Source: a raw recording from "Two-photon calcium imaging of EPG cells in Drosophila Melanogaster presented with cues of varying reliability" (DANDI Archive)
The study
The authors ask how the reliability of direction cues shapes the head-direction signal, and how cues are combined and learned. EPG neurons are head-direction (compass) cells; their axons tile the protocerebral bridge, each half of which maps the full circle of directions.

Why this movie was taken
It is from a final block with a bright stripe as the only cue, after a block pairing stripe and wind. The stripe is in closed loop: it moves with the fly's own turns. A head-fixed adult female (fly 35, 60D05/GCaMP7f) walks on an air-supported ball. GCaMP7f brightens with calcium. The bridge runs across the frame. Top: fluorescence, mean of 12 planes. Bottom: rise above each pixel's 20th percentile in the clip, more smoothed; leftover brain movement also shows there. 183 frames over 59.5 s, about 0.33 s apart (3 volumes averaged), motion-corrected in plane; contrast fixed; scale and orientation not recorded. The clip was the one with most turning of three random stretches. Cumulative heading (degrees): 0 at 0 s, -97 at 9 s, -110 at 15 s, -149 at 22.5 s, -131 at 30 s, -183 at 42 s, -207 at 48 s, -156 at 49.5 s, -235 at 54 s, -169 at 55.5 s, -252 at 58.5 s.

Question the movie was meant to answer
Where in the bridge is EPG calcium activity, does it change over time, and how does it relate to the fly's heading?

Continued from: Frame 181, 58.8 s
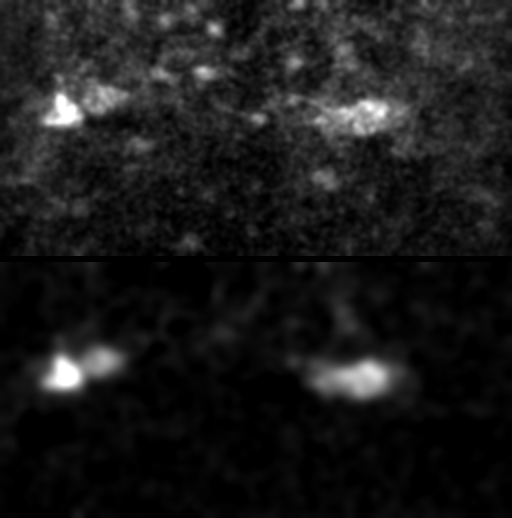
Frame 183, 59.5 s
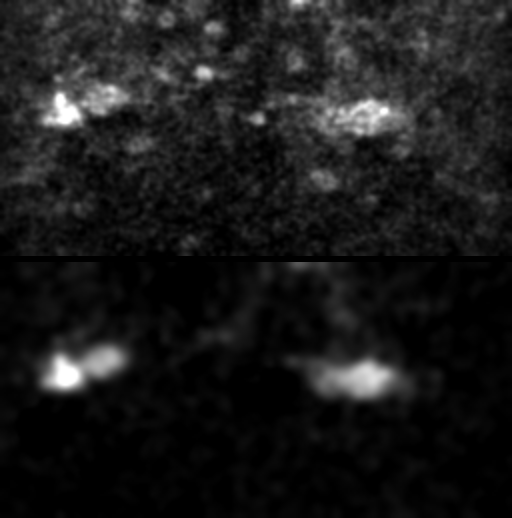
The EPG bump now holds at its new direction, so the fast swing has ended. In one half, the third glomerulus from the active outer end stays the peak with the fourth sharing, and the second stays dark. In the partner half the outward arbor keeps the lead; its trailing shoulder persists and a faint glow remains at its leading edge, changes too small to call a step. Recurrent excitation with broad inhibition probably maintains this position once PEN drive from the two halves balances again. The end of movement within about half a second of the last heading value (−252° at 58.5 s) suggests that the shift after 58.5 s was brief lag or the tail of the turn.

Over the clip one compact bump has followed turns in both directions at roughly one glomerulus per 40 to 48°, starting with the small positive turn at 1.5 s. Its net travel, about six glomeruli or 270°, lies within 20° of the heading, so the offset stayed roughly constant apart from a drift of a few tens of degrees while the fly paused near 25 s. This clip alone cannot show what wind training changed.

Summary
EPG neurons encode direction as one bump of activity, which the bridge repeats once per half. From other work, unequal PEN drive during turns shifts the bump, visual input anchors it and broad inhibition keeps it compact. GCaMP7f shows one active cluster per half at 0 s, and the two shift in parallel. The bump first makes a small move with a +12° turn, returns by 3.6 s, and by 9.2 s has gone two glomeruli the other way, to the end of each map. It wavers across the seam (14.4 s), crossing at 16 s, slipping back by 19.9 s and crossing again by 21.6 s, each time with a matching turn. It then weakens from 22.9 to 27.8 s almost without moving. After retreats near 30 and 44 s, it advances to 47.7 s, returns by 50.0 s, advances to 54.3 s, returns by 55.2 s, and settles farther on by 59.5 s.

With about eight glomeruli per map, the net travel is about six glomeruli, or 270°, close to the recorded −252°.

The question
Calcium sits mostly in one to three neighbouring glomeruli per half, at matching map positions, and moves along the bridge and across its seam. More negative heading shifts it one way and turning back reverses it, at roughly one glomerulus per 40 to 48°. Changes in bump position between heading samples follow changes in heading closely (correlation about 0.9 in size), with the bump behind by 0.3 to 0.4 s, about one frame, part of which may be GCaMP7f. The offset between bump and heading varies by only about 15° (standard deviation). The clearest evidence is 1.3–3.6, 15.4–16.7, 29.1–32.7, 47.7–50.0, 53.3–55.2 and 56.2–58.8 s.

The movie answers where and whether activity changes clearly, and shows that the bump tracks heading. It cannot say which input drives it: headings are recorded every 1.5 s, the fly never completes a circle, and glomerulus borders are approximate. Closed loop confounds stripe with self-motion, and the clip cannot show what wind training changed.

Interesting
1. Off-bridge spots light up in sequence as the bump moves: one bright at 0 s and gone by about 14 s, another rising from 2 to 4 s, and a pair at 8.5–9.2 s as the bump nears the seam, which brightens again around 30 s and is quiet by 53.3 s. They are probably EPG somata, with calcium lingering for seconds. Moderately sure; the bridge does not shift sideways when they change, but they lie near the field edge, so depth could contribute. Test by tracing neurites in a volume and computing each spot's heading tuning.

2. The bump dims twice while the fly hardly turns, from 9.5 to 13.4 s and from 22.9 to 27.8 s, when it roughly halves but almost keeps its position. Inactive tissue keeps its brightness, and in another fly of the study the bump likewise fades during stops and brightens with turns. So amplitude probably follows movement, as reported elsewhere (PMC5440168, PMC9729112), separately from direction. Fairly sure of the drop, less of its cause. Test against ball speed, with a calcium-insensitive label.

3. In the second pause the weak bump creeps some 20° ahead of the heading, and near 28 to 29.4 s a faint second rise appears three to four glomeruli away in both halves. When the fly turns by only 11°, the bump moves back nearly a glomerulus and the second rise is gone. A dim bump may be less well held, and a turn may renew it and let the stripe correct it. Low confidence, from one event. Test over many pauses, with and without the stripe.

